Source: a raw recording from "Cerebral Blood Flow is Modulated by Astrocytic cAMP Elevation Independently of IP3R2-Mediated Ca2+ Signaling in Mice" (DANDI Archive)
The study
The authors ask whether raising cAMP in astrocytes, cells that wrap the brain's vessels, changes vessel diameter, and whether this needs calcium release through IP3R2. bPAC, a bacterial enzyme that makes cAMP under blue light, is expressed in mouse cortical astrocytes by AAV.

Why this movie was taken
It is one of many recordings comparing bPAC with control mice; it was not chosen for its content. Awake male, 12 weeks, bPAC; the strain is recorded as B6.129S4-Itpr2^(tm1Kmik), the IP3R2 knockout line, but this animal's genotype is not stated further. Somatosensory cortex from above, one-photon macroscope. Albumin-mScarlet labels plasma, so surface vessels are bright. Left: fluorescence. Right: smoothed change from the first 14 s (grey none, white brighter, black dimmer; ±5%). Bright lines along both walls mean widening, dark lines narrowing, one of each movement. Blue light 14.2-15.2 s; dimming of all vessels during it is light leak. Clip 0-89.4 s, 150 frames, about 0.6 s apart, each averaging 3 raw frames; excerpt of a longer recording. Small sideways shifts were corrected and broad brightness changes divided out; slow, even brightening of all vessels can come from background bleaching. Scale not recorded; the view may be rotated or mirrored.

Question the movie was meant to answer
Do surface vessels change in diameter or brightness after the blue-light pulse, and if so which, when and in what direction?

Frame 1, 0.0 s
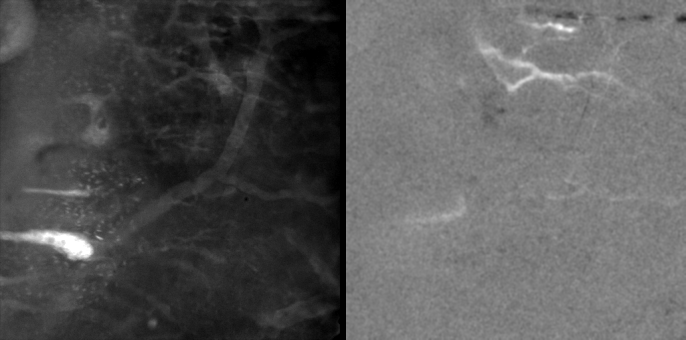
The cortical surface is fed by pial arterioles, whose smooth muscle sets their diameter, and drained by wider, more compliant veins. Astrocytes form the brain's surface border and wrap penetrating vessels with endfeet, from which they can release vasoactive signals. Here astrocytes carry bPAC, so the blue pulse at 14.2 s should raise their cAMP directly. If vessels respond without IP3R2, calcium release through that receptor is not required; the strain suggests a knockout, but this animal's genotype is unconfirmed.

No light has been given yet, and the vessels are already not uniform. Plasma albumin-mScarlet outlines a broad, forked trunk, probably a vein from its calibre and smooth course, which sits at its baseline average. A thinner branching vessel crossing near its upper end is about 2% brighter than its own 14 s mean along its length; a cluster of short segments near the upper trunk is at least as bright, a hooked vessel beside the lower trunk less so, and the side branch off the fork only slightly. The thin vessels brighten through their whole lumen without separate wall lines, so they probably hold more plasma and fewer red cells rather than being clearly wider. Spontaneous vasomotion or arousal is common in awake mice and could do this, although a small focus or tissue shift could contribute. Any later response must therefore be judged against this ongoing fluctuation.

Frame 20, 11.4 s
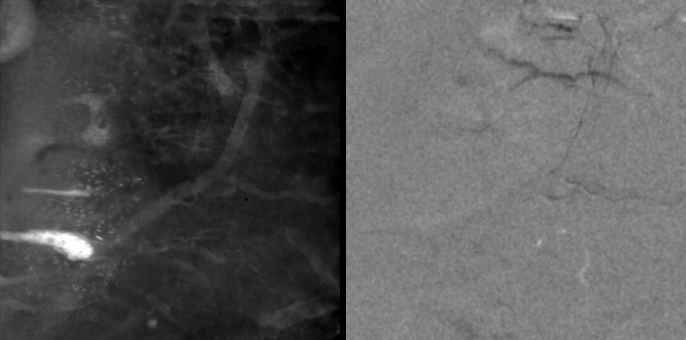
Before any light, the thin superficial network fills and clears with plasma-rich blood in an ordered sequence, while the trunk neither widens nor narrows lastingly. The crossing vessel loses its early brightness by 1.8 s and stays about 1% below its mean until 7.2 s. From 8.4 to 10.2 s it is bright again, at about 2%. At 8.4-9.0 s a tortuous vessel with a swollen end and a separate forked vessel beyond the lower trunk brighten as well, by up to 3.5%; both clear by 9.6 s, as two arms of a loop joining the crossing vessel turn dark, and the crossing vessel itself is dim once more by 10.8 s. Connected vessels that brighten, darken and clear in turn fit red-cell-poor and red-cell-rich blood passing through better than smooth muscle relaxing, or a focus change shared by all of them. Because these bright episodes raise the 14 s mean, the dim state is probably the usual one rather than constriction.

The trunk's apparent width stays within about 4% of its average. It gains mainly one bright wall at 9.6-10.2 s and a faint dark line at 11.4 s, which is the brain shifting sideways. A bPAC effect would need to exceed these swings and outlast them, ideally on both walls.

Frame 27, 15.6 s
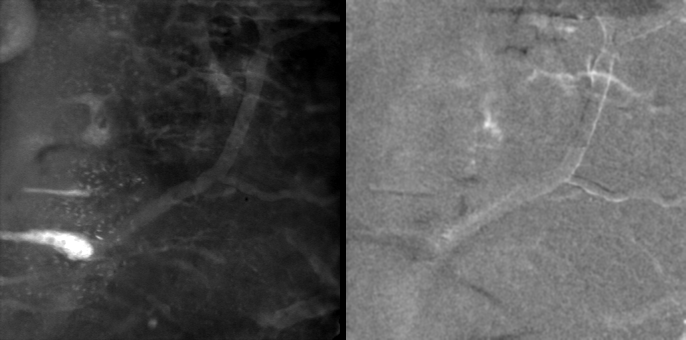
The trunk vessel appears to begin widening around the light pulse, but so early that astrocyte cAMP is not the obvious cause. Before the light, its upper part carries only a single dark line, and a thin curved vessel below the fork brightens for some seconds, more of the spontaneous fluctuation. At 14.4 s one wall near the fork starts to brighten; by 15.0 s bright lines run along both walls over part of the trunk, a widening of about 5% that has eased to about 3% by 15.6 s, with the light off. One bright wall, and a bright line beside a dark one on the side branch, show that displacement is mixed in.

The thin network starts another filling: at 15.6 s the swollen end of the tortuous vessel and the crossing vessel brighten together, as they did at about 9 s without light.

The early rise does not need bPAC. One of two control mice given the same pulse widened its surface vessels by about 4-9% over the same seconds, along with tissue movement, so startle or arousal is likely. Blue light trains also dilate arterioles in mice with no opsin (PMC5290324). Speed alone does not exclude astrocytes, since exciting them with channelrhodopsin raised cortical flow within about 1 s (PMC4468581), though cAMP may act more slowly. Whether the paired lines persist is the test.

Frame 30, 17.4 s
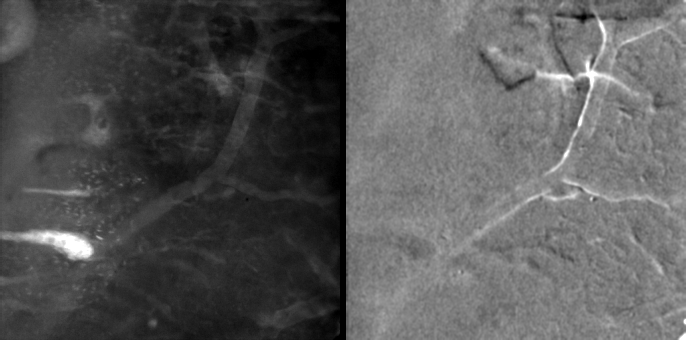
The trunk is widening while the brain also moves. After easing to about 2% at 16.2 s, its width rises to about 9% above baseline by 17.4 s, 3 s after light onset, in both its upper part and its lower part, and the side branch widens too. The walls brighten unequally, a strong line on one side and a fainter partner on the other, and fine tissue detail beside the trunk shifts by a fraction of a vessel width, so displacement hides part of the change. Displacement alone would move both walls the same way rather than apart.

The crossing vessel repeats what it did before the light. It fills from 15.6 s with the swollen end and tortuous vessel, and by 17.4 s these have cleared and the loop arms have turned dark while it stays bright, the order seen at 8.4-10.2 s. It is therefore no evidence of a response to the pulse. The beaded line on the trunk's wall meets it and might be a fine arteriole beside the larger vessel.

Early cAMP signalling could contribute to the trunk's widening, but arousal, a direct light effect or a venous pressure change with body movement would also fit.

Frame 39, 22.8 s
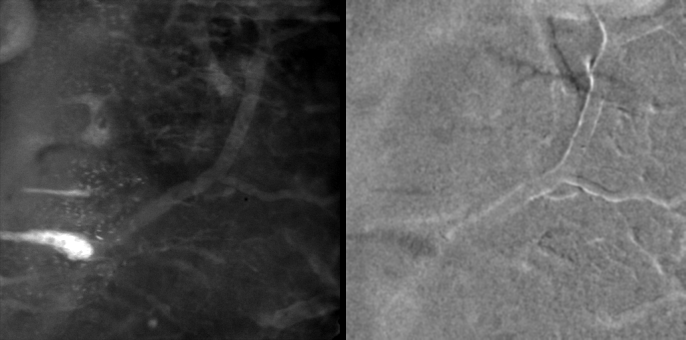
The trunk is now clearly wider, with brain movement superimposed. Both its walls move outward along its upper and lower parts, to about 12-15% above baseline at 18.6 s and again to 11-12% at 21.0 s, dipping to about 6% at 19.8 s; at 22.8 s it is still about 6-7% wider. The centre stays near baseline while the walls brighten, as expected when a vessel takes in more blood. The side branch also widens, but with a bright edge beside a dark one, so it shifts as well.

The thin network runs through another plasma filling. The crossing vessel clears at 18.6 s, refills at 19.8-21.0 s as the forked vessel flashes, and is dark again from 22.2 s. It is bright during some of the trunk's wide moments and dim during others, so the two do not follow one focus change.

If the trunk is a vein, it is probably distending passively, as upstream arterioles admit more blood or as venous pressure rises; if it is an arteriole, its own muscle may be relaxing. In awake running mice pial arteries dilate about 20% and veins about 7% (PMC4181491). Astrocyte cAMP could now plausibly drive this, 4-8 s after light onset. In a control mouse the widening that followed the same pulse had largely gone by about 20 s, so this one lasts longer, but arousal could still explain it.

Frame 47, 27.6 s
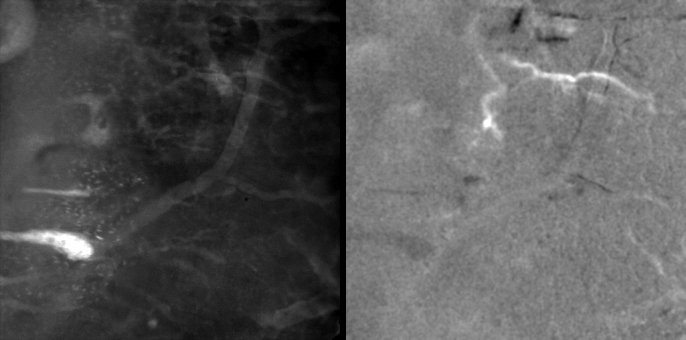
The trunk reaches its greatest width so far and then loses it within about 1 s. It is only about 4% wider at 23.4 s, then 13-16% from 24.6 to 25.8 s along its upper and lower parts, with paired bright walls over most of its length and a widened side branch. By 27.0 s it is back to about 3% and by 27.6 s to baseline. So the trunk has been wider for most of the 10 s from about 17 s, in pulses. Smooth muscle rarely reverses this fast, but a thin-walled vein can follow a change in the pressure across its wall, so passive distension with posture, breathing or straining is a good candidate. The tissue also slides sideways at 23.4-25.2 s, which fits body movement, but both walls moving apart is not displacement.

As the trunk narrows, the thin network refills: the swollen end brightens first at 26.4 s, then the crossing vessel, strongly by 27.6 s. Both were also bright together with a wide trunk at 18.0 and 21.0 s, and this network filled before any light, so the alternation here is not a focus seesaw. If the network is dural, opposite responses are possible, since in awake running mice most dural vessels constrict while pial ones dilate (PMC4181491).

A cAMP contribution to the widening cannot be excluded by its timing, but it did not last beyond about 12 s after light onset.

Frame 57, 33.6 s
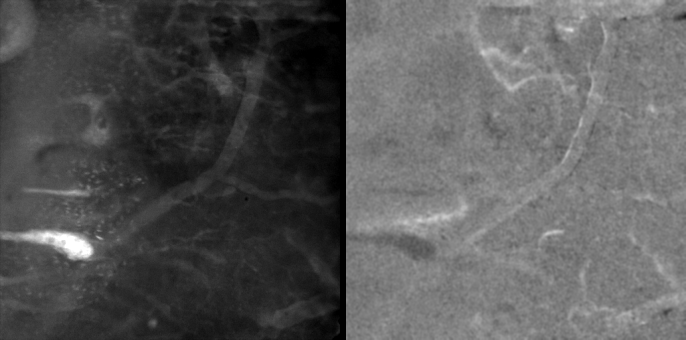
The trunk is filling with a little more label but has lost the widening of the previous seconds. Its width stays within about 4-5% of baseline, and its lumen brightens gently from about 30.6 s, clearest at 31.8-33.6 s. One wall is bright at 28.8, 30.6 and 33.6 s while the opposite edge stays neutral or dark, so sideways displacement remains. Slightly more plasma is possible, perhaps passive venous filling, but so is background bleaching. The side branch brightens at 28.8-31.8 s, then fades.

The thin crossing vessel stays bright to 30.6 s, is dim by 31.2 s, refills to full brightness at 32.4-33.0 s and is gone by 33.6 s, too fast for muscle relaxation. At 29.4-30.0 s, with the swollen end partly cleared, the adjoining loop arms are dark beside it, with a sharp boundary where they meet; by 33.6 s those arms are bright. A hooked vessel beside the lower trunk and the thin curved vessel below the fork also brighten at 33.0 s, the latter as it did just before the light. Red cells distributing unevenly at branches probably explain this, since fewer red cells leave more labelled plasma. No sustained cAMP-driven dilation is evident 19 s after light onset.

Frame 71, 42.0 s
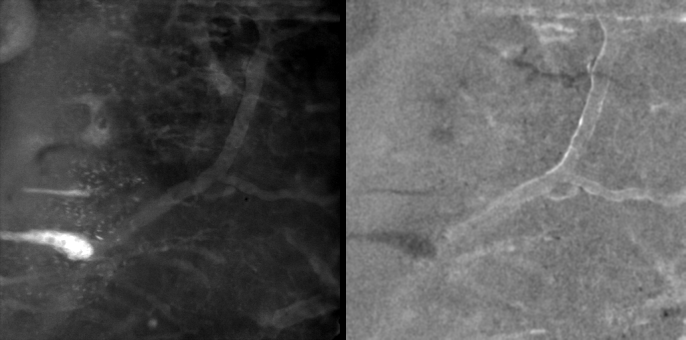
The trunk and its side branch now swell or brighten together in brief episodes rather than holding a steady dilation. The side branch and fork brighten at 34.8 s and fade by 36.6 s. At 39.0 s the upper trunk has one bright wall and one dark, which is displacement. By 42.0 s both edges of the side branch brighten, as does the lower trunk across its width, while the upper trunk's second wall is only faint. Shared filling could do this, and such recurrence would fit slow vasomotion, known at about 0.1 Hz in awake mice. Delayed cAMP-driven relaxation 28 s after light onset is possible, but the latest rise is too new to judge, and focus shifts could also contribute.

The thin crossing vessel is steadier, dark from 34.8 to 42.0 s, strongest near the end. It may be constricting or holding less plasma, but since its early bright episodes raised its baseline, it may simply be in its usual state. The adjoining loop's brightness is gone by 34.8 s, again too quick for muscle.

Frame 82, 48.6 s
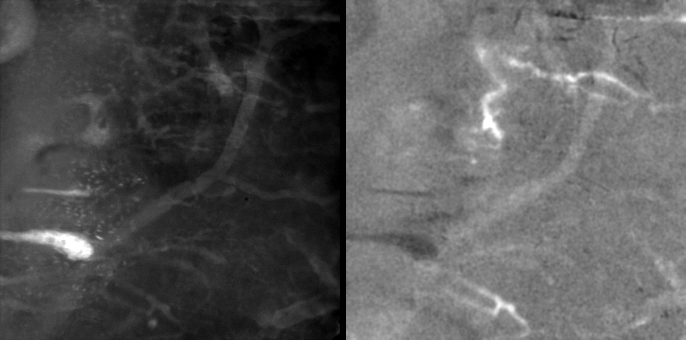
The trunk widens briefly and, as it narrows, plasma-rich blood enters the thin network in order. The rise at 42.0 s does not hold: the trunk is back at baseline width by 45.6 s, so it was not the start of a steady cAMP-driven dilation. At 46.8-47.4 s both trunk walls turn sharply bright, a widening of about 7-11%, with mainly one edge of the side branch, yet by 48.6 s the lines are gone and only a faint brightness across the trunk remains. Smooth muscle would hardly reverse so fast; a compliant vein responding to a pressure change during a movement could.

The swollen end of the tortuous vessel is already bright at 47.4 s, when the crossing vessel is only at its average. The tortuous vessel follows, the crossing vessel brightens progressively from 48.0 s, and the separate forked vessel beyond the lower trunk lights at 48.6 s. This staggered filling fits red-cell-poor blood advancing along preferred routes better than one depth shift, which should reveal them together; fine tissue detail elsewhere hardly changes. A pressure change during body movement probably starts it, but no movement record is available here.

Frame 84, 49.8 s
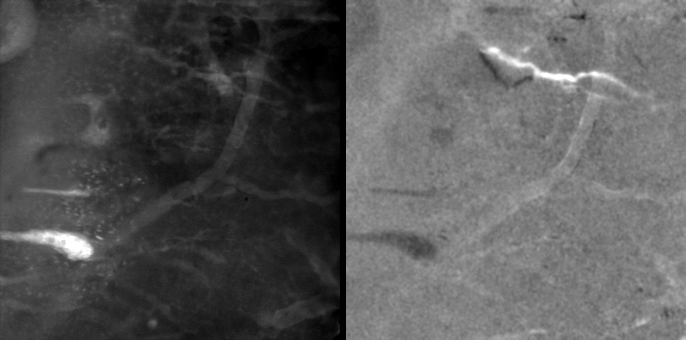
The thin superficial vessels are probably redistributing plasma and red cells at their junctions. The swollen end and the adjoining loop lose most of their brightness by 49.2 s, as the crossing vessel brightens out to the far junction where they meet. By 49.8 s the loop arms joining the crossing vessel are dark, while that vessel stays strongly bright, with sharp changes at the shared junctions. The arms also turned dark behind the clearing swollen end at 9.6-10.2 s, before the light, and at 17.4, 21.0 and 29.4-30.0 s, as if red-cell-rich blood follows the plasma in. Connected neighbours should not diverge so abruptly, and in the same order each time, from a depth shift alone. Probably, pressure changes redirect flow: a segment with fewer red cells holds more labelled plasma, and one packed with them looks darker. Smooth muscle would be unlikely to switch this fast.

The separate forked vessel also returns to baseline between 49.2 and 49.8 s. The upper trunk brightens modestly across its width with faint edges, and the side branch slightly, which could be mild filling, but no sustained cAMP-driven dilation is established 35 s after light onset.

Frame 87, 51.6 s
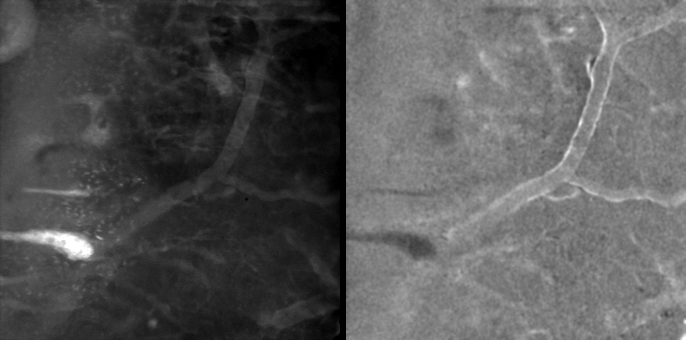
The trunk widens again here along with its branches, while the awake brain also moves. At 50.4 s one trunk wall is still marked by a dark line and its width is at baseline. By 51.0 s it is about 6-7% wider, and by 51.6 s about 9-12%, with both walls bright along the upper trunk and into its upper fork, and the centre nearer baseline. This is less than the 13-16% reached at about 25 s. The side branch brightens mainly along one edge, dark beside it near the fork, and a twig on the trunk has the same bright-dark pairing, so displacement contributes.

The crossing vessel loses its strong brightness by 50.4 s, before the trunk's walls light up, and its loop brightens only faintly and briefly, again too fast for smooth muscle. A rise of about 10% in 1.2 s fits a compliant vessel filling under pressure, or a quick arousal-linked arteriolar dilation; cAMP-driven relaxation 37 s after light onset is possible, but earlier widening vanished within seconds, so persistence is again the test.

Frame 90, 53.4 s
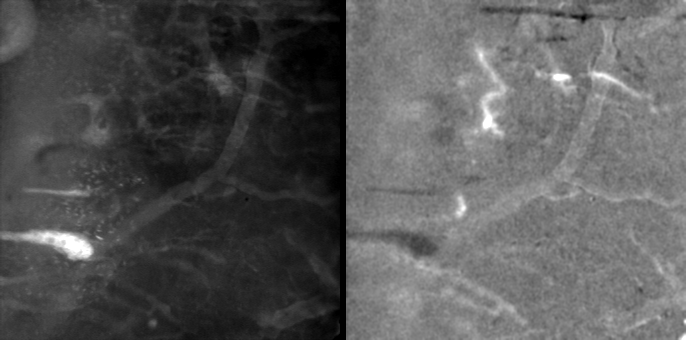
The trunk's widening is real but short. About 6-8% remains at 52.2 s with both walls marked, and only about 2-3% at 52.8-53.4 s, leaving faint brightness across its width; this is faster than a muscle-driven dilation should reverse. The side branch again shows a dark edge beside a bright one at 52.8 s, so movement contributes.

The thin superficial vessels now fill with labelled plasma piece by piece. At 52.2 s the crossing vessel brightens over the trunk and in a short segment beside it, while the trunk's walls are still bright, so a focus seesaw fits poorly. The tortuous vessel, which leads into a loop arm, lights from its swollen end to most of its length by 53.4 s; the forked vessel beyond the lower trunk has a short bright stretch at 52.8 s that becomes fainter and longer, and the hooked vessel beside the lower trunk lights at 53.4 s. Plasma-rich, red-cell-poor blood probably moves through slow, possibly dural, vessels after pressure shifts. Such patchiness 38 s after light onset does not suggest coordinated cAMP-driven dilation.

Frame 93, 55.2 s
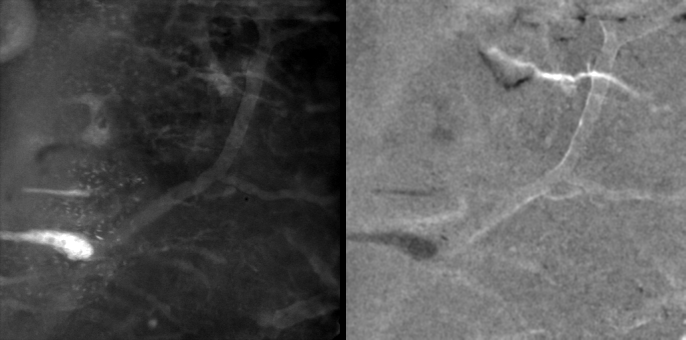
The thin superficial network is switching which branch carries plasma-rich blood. The tortuous vessel filled from its swollen end, and now clears from that end first: it is still bright at 54.0 s, but by 54.6 s only its far stretch stays faintly lit, as a passing plug of red-cell-poor blood would do. That far stretch, which is also a loop arm, turns dark by 55.2 s. Meanwhile the crossing vessel brightens outward from the trunk to their shared junction, recreating the 49.8 s pattern of a bright vessel beside dark arms, which also appeared before the light. Its return supports uneven red-cell partitioning, probably with changing flow. A short bright stretch in a curved vessel beside the lower trunk also lengthens and fades, consistent with plasma spreading along it.

The trunk regains a strong line on one wall and only a faint partner, while the side branch fades. Displacement with at most slight widening fits better than sustained cAMP-driven dilation, 41 s after light onset.

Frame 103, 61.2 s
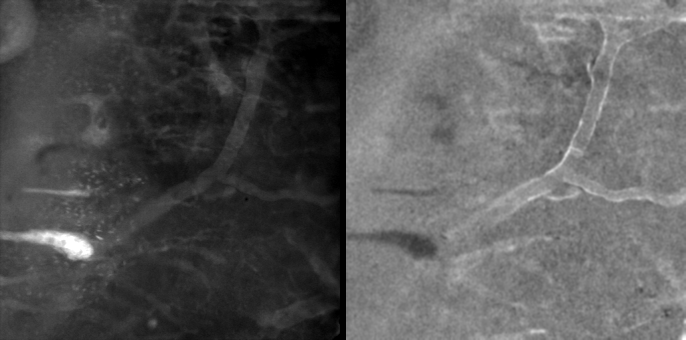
The trunk and side branch are modestly wider again, in pulses, with brain movement superimposed. At 56.4-57.0 s the trunk is about 8-10% wider, with both walls, both edges of much of the side branch and the small vessel loop at the fork bright. It stays 6-8% wider to 58.8 s, though marked mainly on one wall at 58.2 s and mainly on the other at 59.4 s, which indicates sideways displacement. It is nearly back to baseline at 60.0 s and 8-9% wider again on the same vessels at 61.2 s.

The crossing vessel loses its plasma-rich brightness by 55.8 s and stays faintly dark throughout, so the trunk can pulse while the thin network rests; uneven red-cell filling probably still dominates in that network. Slow vasomotion, arousal or changing venous pressure could widen the trunk. Such episodes do not need bPAC, since a control mouse also widened its surface vessels by up to about 10% with no light given at that moment. Cyclic AMP could still add to it 47 s after light onset, but nothing here shows that.

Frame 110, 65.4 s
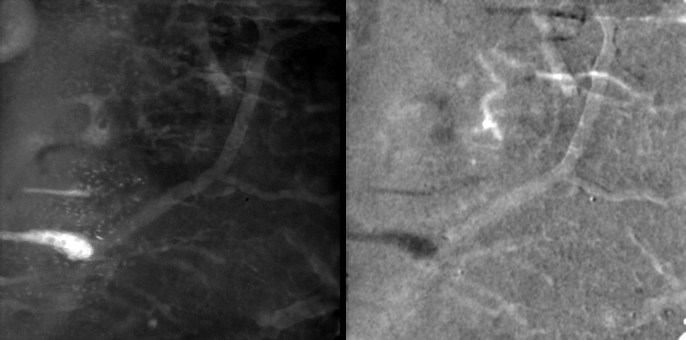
The thin superficial network repeats its plasma redistribution, probably driven by another pressure or flow change as the brain moves. A short cluster of segments near the upper trunk is bright from 61.8 to 64.2 s, then turns largely dark by 65.4 s as the crossing vessel brightens over the trunk and beyond it. The tortuous vessel lights first at its swollen end at 64.8 s and along much of its length by 65.4 s, the same order as around 9 s and 53 s. This recurrence, with opposite changes in neighbouring vessels, supports red-cell-poor blood entering by preferred routes. Tissue texture also changes at 64.8 s as the brain shifts slightly, so movement contributes.

The trunk keeps pulsing rather than holding a width. It falls to about 2-4% above baseline at 62.4 s, returns to about 5-6% at 64.8 s and is back near 2% at 65.4 s. From 63.6 to 64.8 s mainly one wall is marked, and the side branch has a bright edge beside a dark one, so displacement is mixed in. Faint brightness across the lower trunk by 65.4 s could be mild filling or bleaching; no sustained cAMP-driven dilation is established 51 s after light onset.

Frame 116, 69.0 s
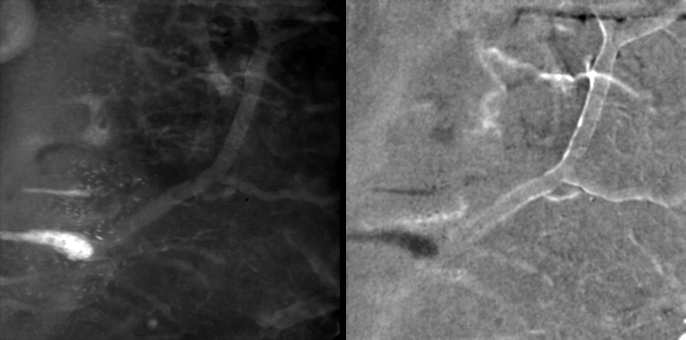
Plasma-rich blood probably travels through the thin superficial vessels here, while the trunk widens in two pulses. The tortuous vessel brightens from its swollen end to its far junction by 66.6 s, then fades, mostly from the swollen end and middle. The forked vessel beyond the lower trunk lights at its far end at 66.0 s, extends toward the trunk at 66.6 s and is nearly clear by 67.2 s. A curved vessel beside the lower trunk fills from a short hook over 1-2 s. Such advancing fronts fit red-cell-poor plasma better than focus. The far loop arm stays bright together with the crossing vessel, so their opposite behaviour at 55.2 s was not a fixed switch.

The trunk is about 8% wider at 66.6-67.2 s, though marked mainly on one wall, about 4-5% at 67.8-68.4 s, and 11-12% at 69.0 s, when both walls are bright, including its upper branch. It widens while the thin network is full; at 25 s it was widest with the crossing vessel dark, and around 57 s it was wide with that vessel dim. The two are therefore not locked together, in phase or against it. The side branch's bright-dark edges still show displacement, and recurrence argues against a single sustained cAMP response.

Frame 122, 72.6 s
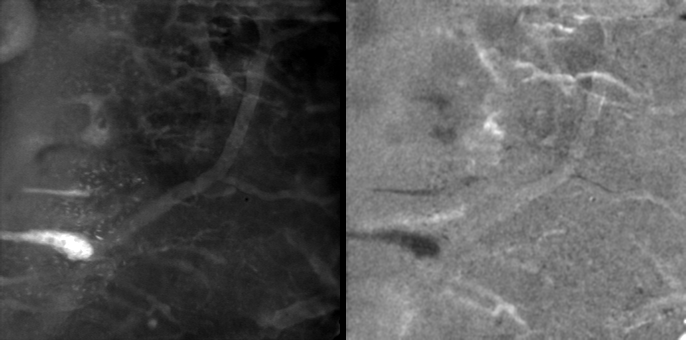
The trunk stays wider for about 3 s, then loses it abruptly as the thin network refills. From 69.0 to 72.0 s it is roughly 5-12% wider with both walls visible, though the second is faint at the 70.2 s dip. The stronger line passes from one wall to the other by 72.0 s, as expected if a widened vessel also shifts sideways. By 72.6 s the width is within 2% of baseline and the side branch has dimmed, too quickly for smooth muscle alone; a compliant vein emptying as pressure changes, with some brain movement, fits better.

Plasma-rich blood changes route meanwhile: at 69.6 s it fills the crossing vessel and one loop arm, at 70.2 s both arms are faintly bright, and by 71.4 s little but the far arm remains. The swollen end starts refilling at 72.0 s, before the crossing vessel and the separate forked vessel brighten at 72.6 s. The trunk stays wide through this clearing, so its width does not depend on the thin network being full. Sustained cAMP-driven dilation remains unestablished 58 s after light onset.

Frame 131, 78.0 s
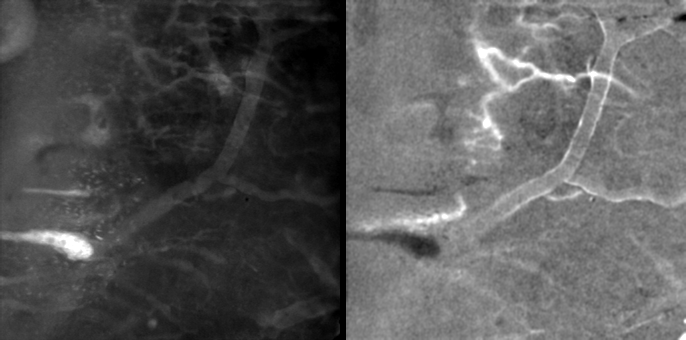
The trunk jumps to a widened state, and much of the thin network is full of plasma at the same time. From 72.6 to 77.4 s the trunk is mostly within about 2% of baseline width, apart from a rise to about 4-6% at 73.8 s. At 78.0 s it is about 12% wider, with both walls sharply bright along most of its length and into its upper branches, so sideways shift alone cannot explain it. This is close to the other late episodes and less than the 13-16% at about 25 s. The side branch and small loop at the fork brighten too. Some 10% in 0.6 s is very fast for smooth muscle, even in an aroused animal; sudden passive filling of a compliant vessel, probably with a movement, fits better.

The thin network does not dim as these walls appear. One loop arm is dark between its junctions at 76.2 s, dark only in a short stretch at 76.8 s, and bright by 78.0 s, probably as packed red cells clear and plasma-rich blood replaces them. The tortuous vessel again fills from its swollen end.

At 64 s after light onset, cAMP could contribute, but similar earlier episodes did not last.

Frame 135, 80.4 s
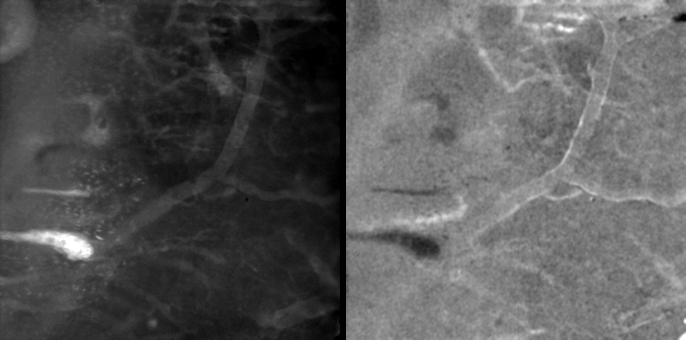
The thin network drains its plasma-rich blood in sequence, probably as red cells return and flow is redirected. Brightness retreats from the fine tips around the swollen end by 79.2 s. The swollen end and tortuous vessel clear by 79.8 s, while the crossing vessel and one loop arm stay strongly bright until they too clear by 80.4 s. Clearing from the swollen end first repeats the order near 9 s, before the light, and near 54 s, and supports flow from there toward the crossing vessel. A single plug is too simple, though: the outer part of the loop goes dim, then returns faintly at 80.4 s, as a short cluster near the upper trunk brightens.

The trunk narrows from about 12% above baseline at 78.0 s to about 4-5% at 79.2 s, where its paired walls are faint, and stays about 6% wider at 80.4 s with mainly one wall marked and a one-edged side branch. The loss is nearly as fast as the onset, so passive filling and emptying with movement fits better than arteriolar muscle. No sustained cAMP-driven dilation is established 66 s after light onset.

